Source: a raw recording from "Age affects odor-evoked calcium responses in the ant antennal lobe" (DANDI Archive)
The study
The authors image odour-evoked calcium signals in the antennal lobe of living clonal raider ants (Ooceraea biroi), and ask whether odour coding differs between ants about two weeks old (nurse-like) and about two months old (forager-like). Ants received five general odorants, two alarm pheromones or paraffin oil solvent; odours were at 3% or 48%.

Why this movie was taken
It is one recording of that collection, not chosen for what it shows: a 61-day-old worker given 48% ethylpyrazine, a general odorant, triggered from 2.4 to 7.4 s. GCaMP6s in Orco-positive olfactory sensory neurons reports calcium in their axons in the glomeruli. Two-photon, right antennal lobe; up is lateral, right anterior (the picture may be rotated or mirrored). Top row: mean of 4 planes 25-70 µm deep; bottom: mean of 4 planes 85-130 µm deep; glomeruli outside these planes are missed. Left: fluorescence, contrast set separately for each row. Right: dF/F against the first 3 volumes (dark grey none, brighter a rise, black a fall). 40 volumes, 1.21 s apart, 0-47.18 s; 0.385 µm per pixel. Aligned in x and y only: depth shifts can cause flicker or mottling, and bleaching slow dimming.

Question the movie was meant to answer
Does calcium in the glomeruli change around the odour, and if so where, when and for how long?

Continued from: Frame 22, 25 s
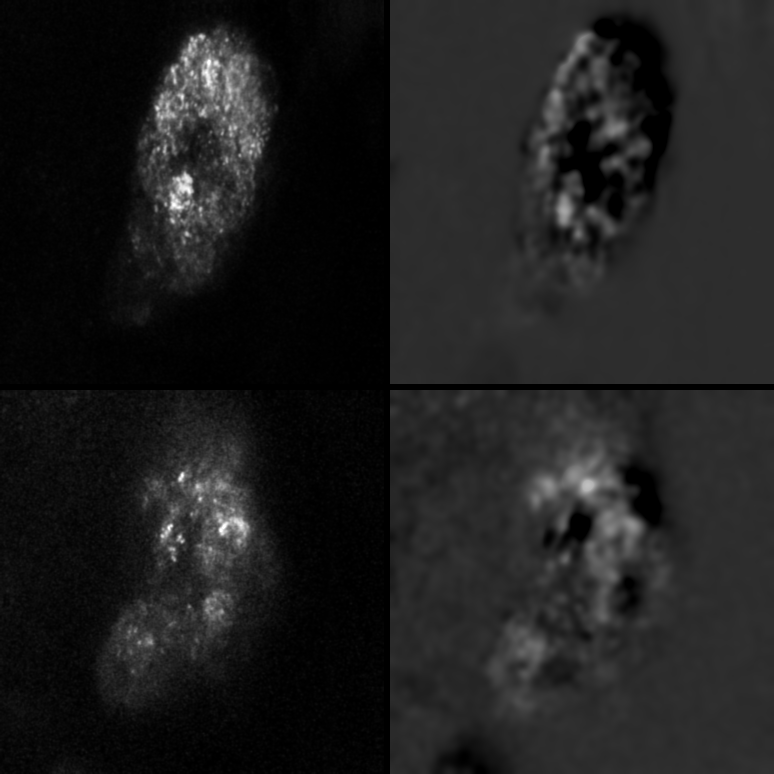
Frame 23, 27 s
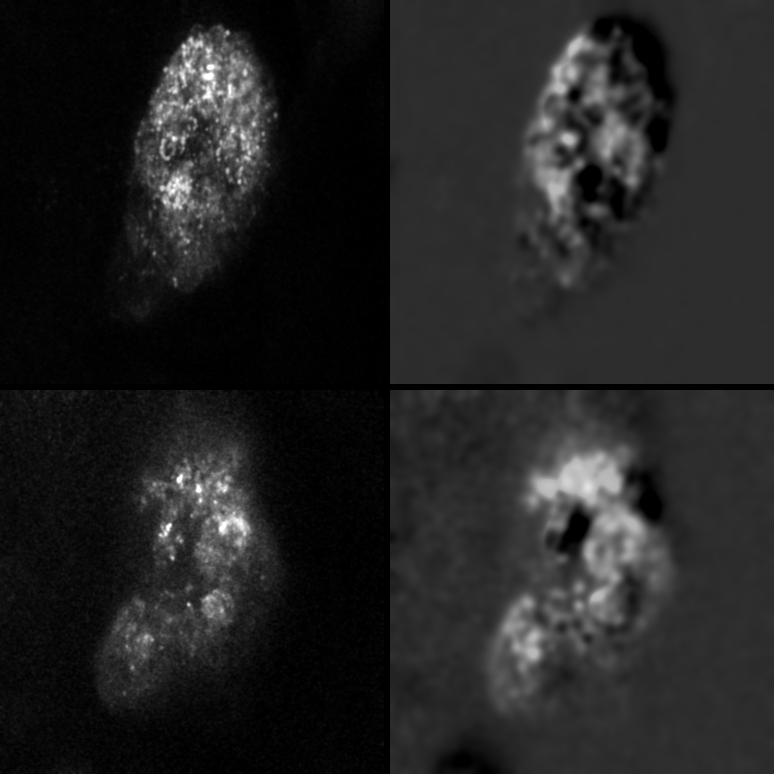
The antennal lobe has probably returned to the depth it held before the 24 s jump, restoring the deep dF/F rise almost 20 s after the odour trigger closed. The lateral group regains its strong, continuous patch, the rounded anterior glomerulus becomes a broad granular disc again, and the deep ring and posterior-medial territory rise with them. In the shallow planes the ring glomerulus reappears and its compact neighbouring cluster spreads out. Renewed firing could brighten terminals, but would hardly bring back the earlier outlines at both levels.

Position therefore explains most of this rise, although extra calcium in the lateral group, which gains most, cannot be excluded. The drop at 24 s was a brief excursion, probably from muscle contraction or a haemolymph pulse.

The shallow ring tracks these large jumps, while missing smaller or partial deep movements. The deep planes recovered first, which fits lobe deformation or movement during a scan.

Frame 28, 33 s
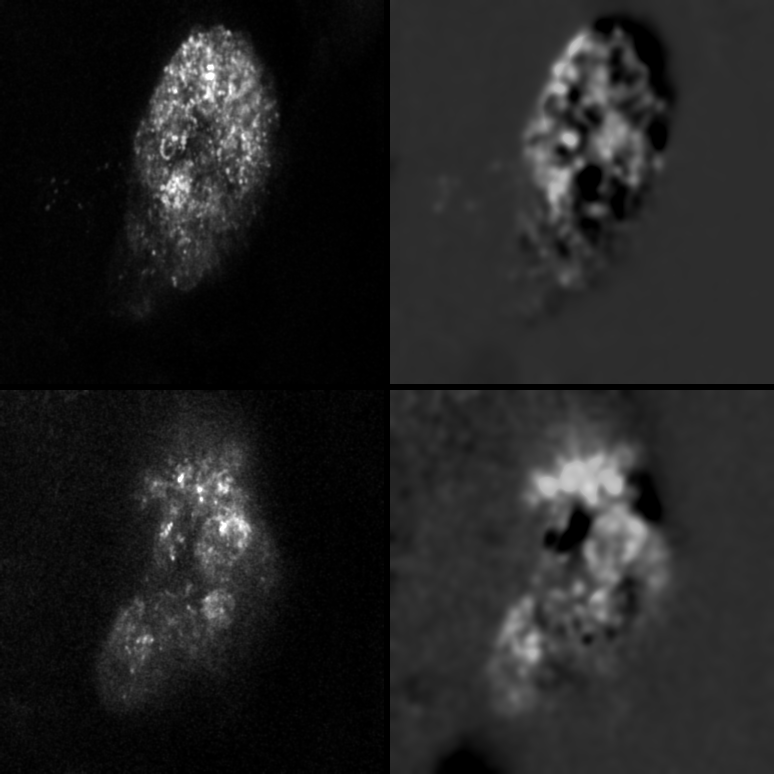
The antennal lobe stays near its raised-signal position, with slow drift and no new jump, so deep dF/F remains high about 25 s after the odour trigger closed. The lateral group keeps its strong patch throughout while the shallow ring glomerulus and its neighbouring cluster stay visible. Persistence alone does not rule out an odour response, since sensory axons in these ants can stay active long after a five-second pulse. But this plateau was broken and restored by the 24 s jump, so a lasting offset from the baseline volumes explains it better. The small anterior glomerulus keeps a lead of only about a tenth over its surroundings, which could be a remnant of its probable response or an effect of depth.

Smaller changes point to continuing drift. Faint points appear posterior to the lobe in the shallow planes from about 30 s and are clearer at 33 s, probably tissue entering the imaged depth. Meanwhile the deep ring breaks into patches and the posterior-medial territory's rise narrows. One shallow spot beside the ring fades at 28–30 s, then returns; brief calcium change is possible, but so is a small movement.

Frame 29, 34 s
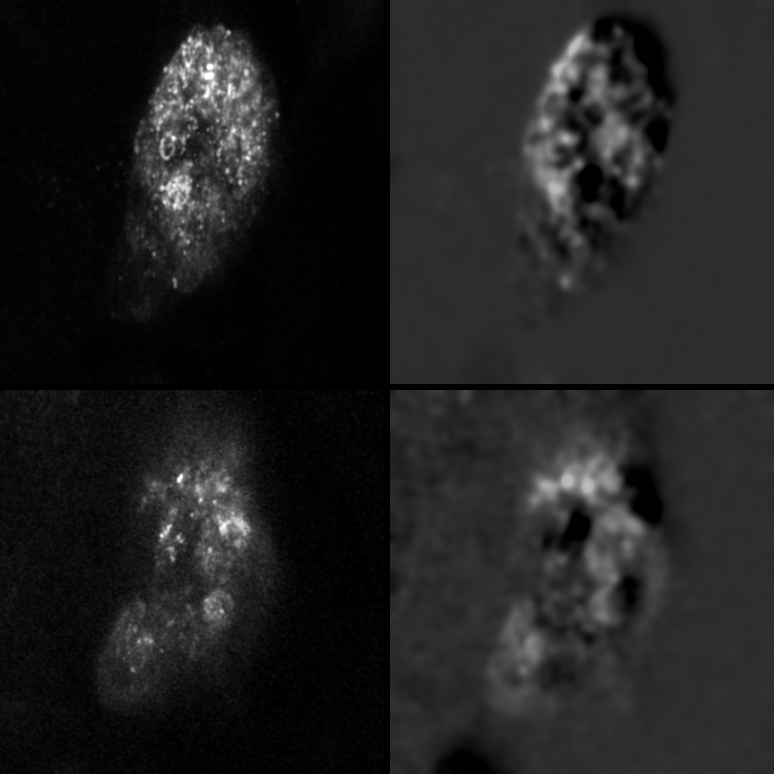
The antennal lobe probably makes a partial depth shift, so the broad weakening of the deep rise, about 27 s after the odour trigger closed, is not good evidence of sensory axons clearing calcium. Within one volume the lateral group's strong patch shrinks to separate weaker spots, and the rounded anterior glomerulus and posterior-medial territory dim with it. Outlines change too: the rounded glomerulus loses its complete contour, while the deep ring glomerulus sharpens and a dark gap deepens along its anterior side.

In the shallow planes the ring glomerulus stays visible as a cleaner oval, and its neighbouring cluster keeps its place, so this is smaller than the 24 s jump. The faint points posterior to the lobe nearly vanish, so the 33 s note's slow drift was at least partly reversible. The shallow spot beside the ring also loses its rise. A fall in lateral-group firing could contribute, but cannot be separated from this movement.

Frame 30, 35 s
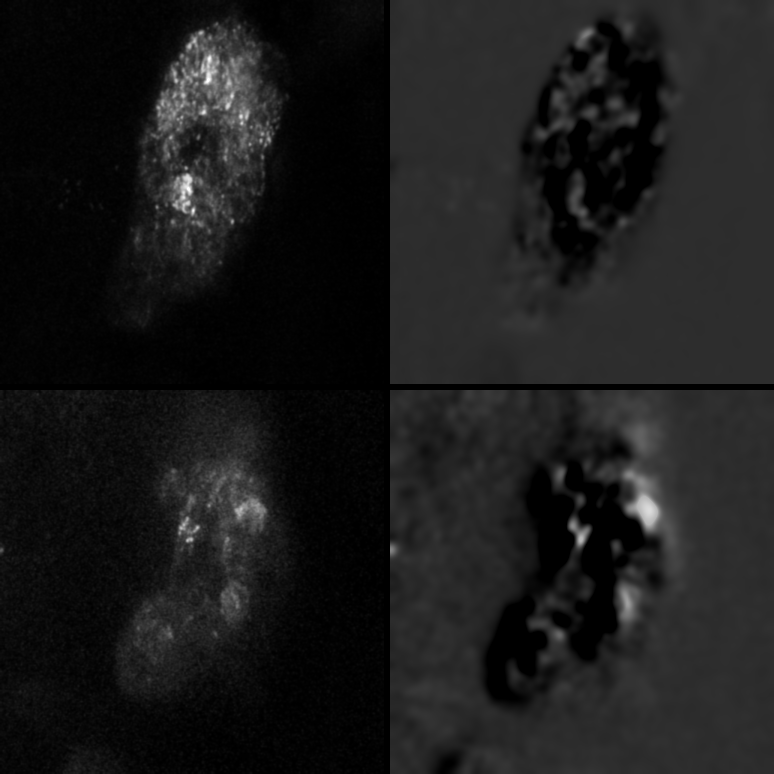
The antennal lobe makes another fast excursion, almost 28 s after the odour trigger closed, so the near-total reversal of dF/F does not mean its sensory axons have been silenced. The deep ring glomerulus, the rounded anterior glomerulus, the spotted posterior cluster and the posterior-medial territory all move together, anteriorly and slightly laterally, as at 1 s. Each of the first three now brightens a place that was dark at 34 s, while the places they left fall. Those dark gaps were therefore probably imprints of the 1 s position in the baseline, and the gap beside the deep ring should not count as separate evidence of a depth change at 34 s.

Depth probably shifts too: the lateral group largely disappears, and in the shallow planes the ring glomerulus vanishes and its neighbouring cluster becomes compact. Shallow tissue moves less than deep tissue, so the lobe probably deforms or moves during the scan. Muscle contraction or a haemolymph pulse could drive this, though neither is visible.

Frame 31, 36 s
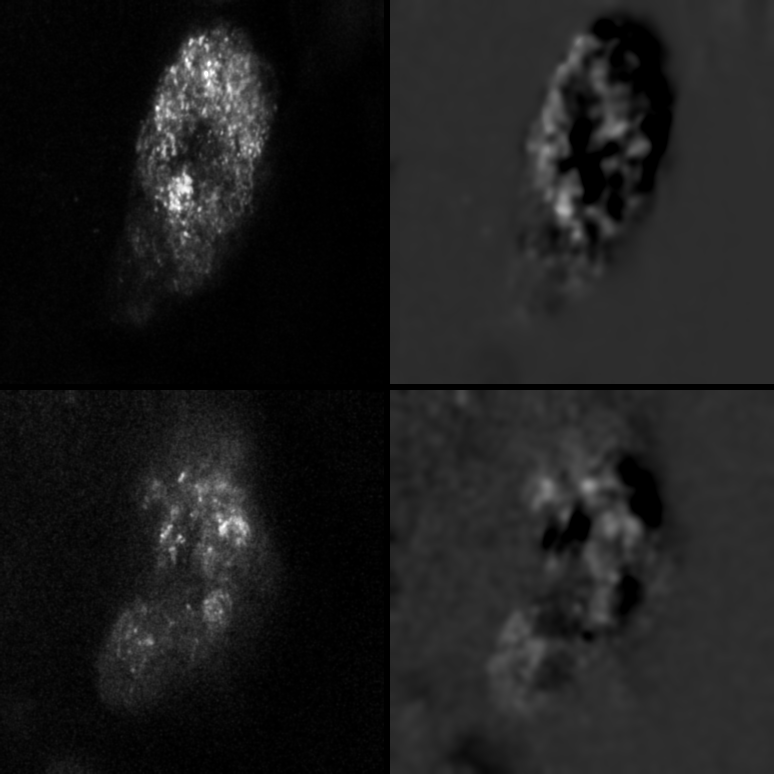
The antennal lobe swings back within one volume, so the 35 s excursion, like the one at 1 s, was brief, and its sensory axons were probably never silenced. The deep ring, the rounded anterior glomerulus, the spotted posterior cluster and the posterior-medial territory all return posteriorly and slightly medially. The dark gaps reappear in the places that the first three have just left, which supports the 35 s reading that they are imprints of the 1 s position.

Depth has probably not fully recovered. The shallow ring glomerulus returns only as a broken outline, much as at 6 s, and its neighbouring cluster stays compact, while the small anterior glomerulus again shows as a bright, partial ring beside a faded granular disc, as at 24 s. The lateral group shows only modest, separate rises rather than its 33 s patch. This again links strong deep dF/F to depth, about 29 s after the odour trigger closed. Tissue springing back after a muscle contraction or haemolymph pulse would fit, but neither is visible.

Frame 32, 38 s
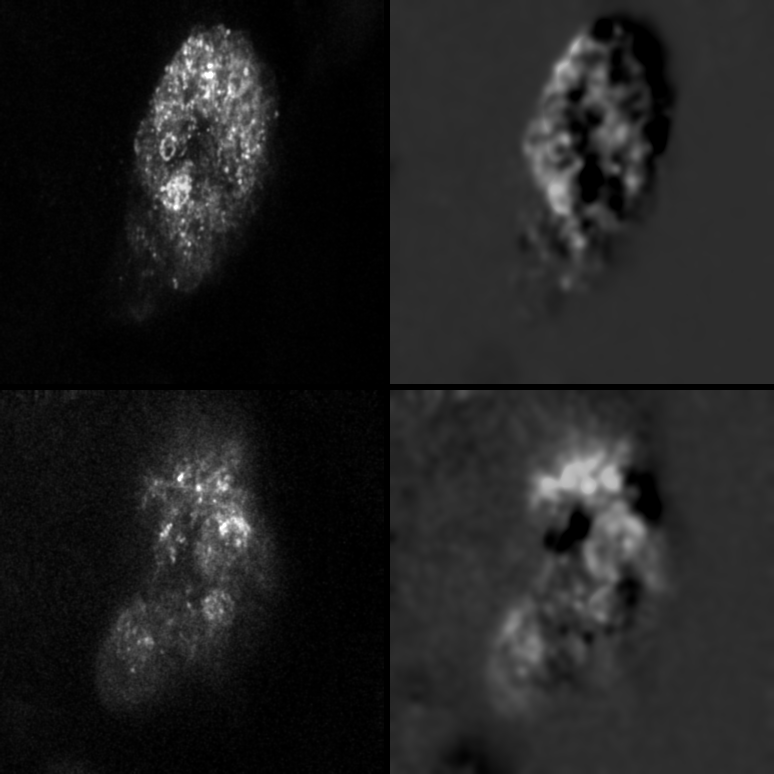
The antennal lobe completes its recovery from the 35 s excursion by probably regaining depth, so the large deep dF/F rise, about 30 s after the odour trigger closed, is not good evidence of a new odour response. The return came in two steps: the glomeruli sprang back sideways by 36 s, and now, with the deep ring and spotted posterior cluster almost stationary, the outlines change. The shallow ring glomerulus closes into a complete ring, its compact neighbouring cluster opens into a broader granular patch, and the rounded anterior glomerulus's wide disc returns beside the small partial ring.

The lateral group gains most, its separate rises merging into a strong continuous band as extra bright terminals appear in the fluorescence. The same pairing with the shallow ring at 27 s makes depth the likelier cause. Firing in the lateral axons could add calcium, but a burst would have to coincide with this repositioning by chance, or share a cause with it.

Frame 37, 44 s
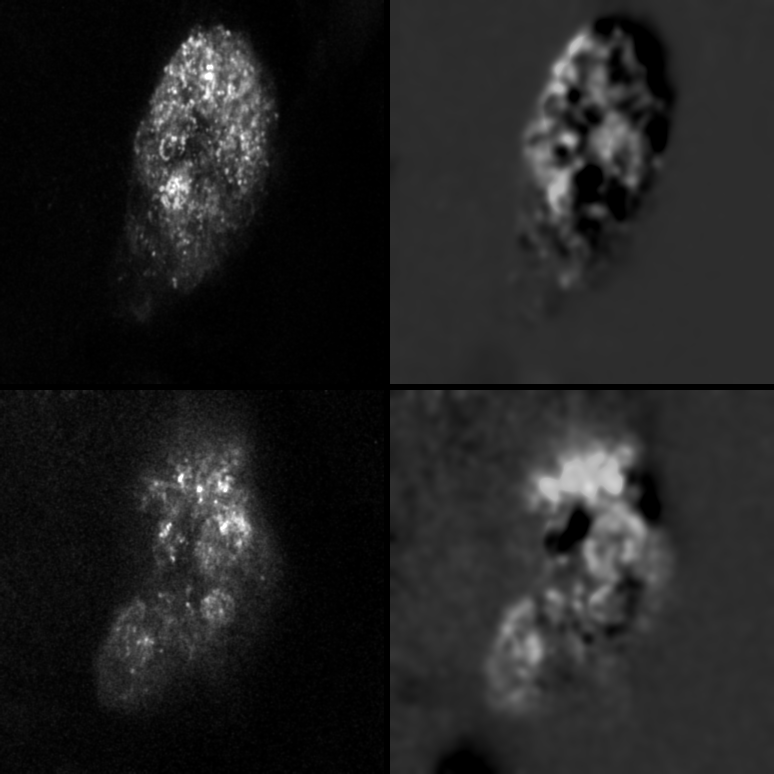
The antennal lobe drifts slowly without another sideways jump, and the lateral group's raised signal grows instead of decaying about 36 s after the odour trigger closed. Its band thickens mainly by 40–42 s and holds at 44 s, while the deep ring and spotted posterior cluster keep their places. Odour responses can last this long in these ants, but this signal has collapsed and returned with each jump of the lobe, so ethylpyrazine is an unlikely driver. In another recording of this ant with the same odour, the lateral group swings up and down at unrelated times.

Gradual depth change is the likelier cause, because outlines alter at both levels. The rounded anterior glomerulus's rise becomes more ring-like, the posterior-medial territory's rise extends posteriorly, and a second curved outline appears beside the shallow ring as the neighbouring cluster shrinks. A shallow spot next to that ring brightens by 41–42 s, with a dark spot forming alongside it, as shifted terminals would produce. Slow spontaneous firing in the lateral axons could still contribute, since that group again gains most while nearby landmarks stay put sideways.

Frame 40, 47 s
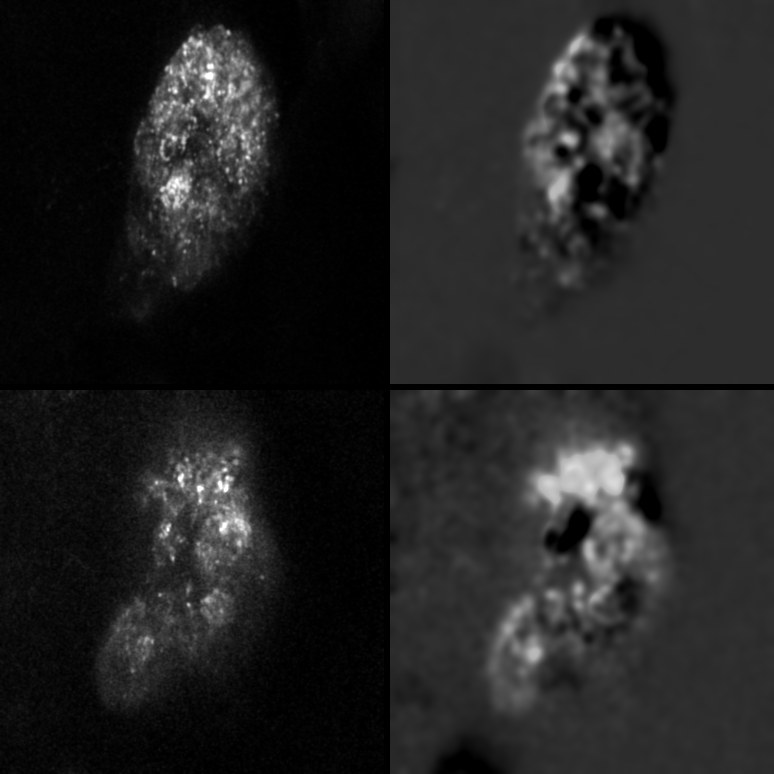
The antennal lobe ends the recording near its 44 s position, still drifting slightly, and its lateral group of glomeruli holds a strong raised signal almost 40 s after the odour trigger closed. Those axons show neither clear further growth nor decay, so a lasting depth offset from the baseline volumes remains the likeliest cause, although sustained firing is not excluded. Bleaching would dim them instead. The small anterior glomerulus no longer leads its surroundings.

The posterior-medial territory changes most: from 45 s its rise narrows to a posterior rim and one compact bright spot. Local calcium entry could light such a spot, but the deep ring's outline is also shifting, which again fits drift. The shallow planes barely change.

Overall, only the small anterior glomerulus shows a rise that can probably be separated from movement: it pulled ahead of its neighbours from about 7–8 s, peaked near 10 s and had largely faded by 21–24 s. Weak, brief or out-of-plane responses elsewhere could be hidden. Depth-corrected data and solvent trials would be needed to confirm it.

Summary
Orco-positive sensory neurons send axons from the antenna to glomeruli in the ant's antennal lobe, where odour-driven spikes admit calcium and GCaMP6s brightens. Here, movement of the lobe dominated the signal, but one small glomerulus probably responded to ethylpyrazine. The lobe swung about 8 µm anteriorly and back between 0 and 2 s, before any odour could act, so the baseline mixes positions. Around the odour (2.4–7.4 s), deep glomeruli brightened together at 4 s, fell to their starting level at 6 s and brightened again at 7 s, while the shallow ring glomerulus was complete, broken and complete again. From 7–8 s, terminals at the anterior edge of the rounded glomerulus pulled ahead of their neighbours, peaking near 10 s and largely fading by 21–24 s. The broader deep rise persisted, collapsed at 24 s as outlines changed, and had returned by 27 s. A weaker shift at 34 s preceded a sideways excursion at 35 s; the lobe sprang back by 36 s and probably regained depth at 38 s. The lateral group stayed strong to 47 s. Muscle contraction or haemolymph pulses probably moved the lobe, but neither is visible.

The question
Glomerular calcium probably changed in one place. A small glomerulus at the anterior edge of the rounded one began to stand out at about 7–8 s, some five seconds after the trigger. It peaked near 10 s at about 45% above its 0 s level, roughly a quarter more than its surroundings, and lost most of that lead by 21–24 s. The same patch brightened from about 7–8 s in a steadier recording of this ant with the same odour, and it also responds to 3-hexanone. Confidence is moderate: other places, notably the faint anterior margin, changed as much here, and the case rests on the repeat. The broad rise at 4 s and the lateral group's swings follow depth and have no defensible onset or duration. Their persistence alone would not exclude odour, since 3-hexanone responses in this ant far outlast the pulse, but the collapses at 6 and 24 s with altered outlines do point to movement. Weak or out-of-plane responses could be hidden.

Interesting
1. The probable ethylpyrazine response is slow and outlasts the pulse, whereas 3-hexanone raises many deep glomeruli in this ant within about two seconds. Ethylpyrazine responses also begin at about 6–8 s in two other ants, one lasting to the end of the recording. Slow vapour delivery or slow receptor activation could explain the delay; this is a guess. Measuring vapour at the antenna, with solvent trials, would test it.

2. The lobe makes fast, reversible excursions (1, 24 and 35 s), and at 35 s deep tissue moves about 8 µm while shallow tissue barely moves. The brain may deform under muscle or haemolymph forces, or move partway through a scan. The movement is near certain, its cause a guess. Filming the antennae, mouthparts and heart during faster volumetric imaging would test it. The lateral group's late rise, opposite to the fading spotted cluster, recurs in another recording of this ant and probably reflects the same kind of depth change.

3. Some glomeruli look hollow. In honeybees and flies, sensory terminals line a glomerulus's outer cortex and leave the core to other neurons (PMC3807565); a filled form may then be a cut through the cap. I am moderately confident that this holds here. Fine z-stacks with synaptic and projection-neuron labels would show it.

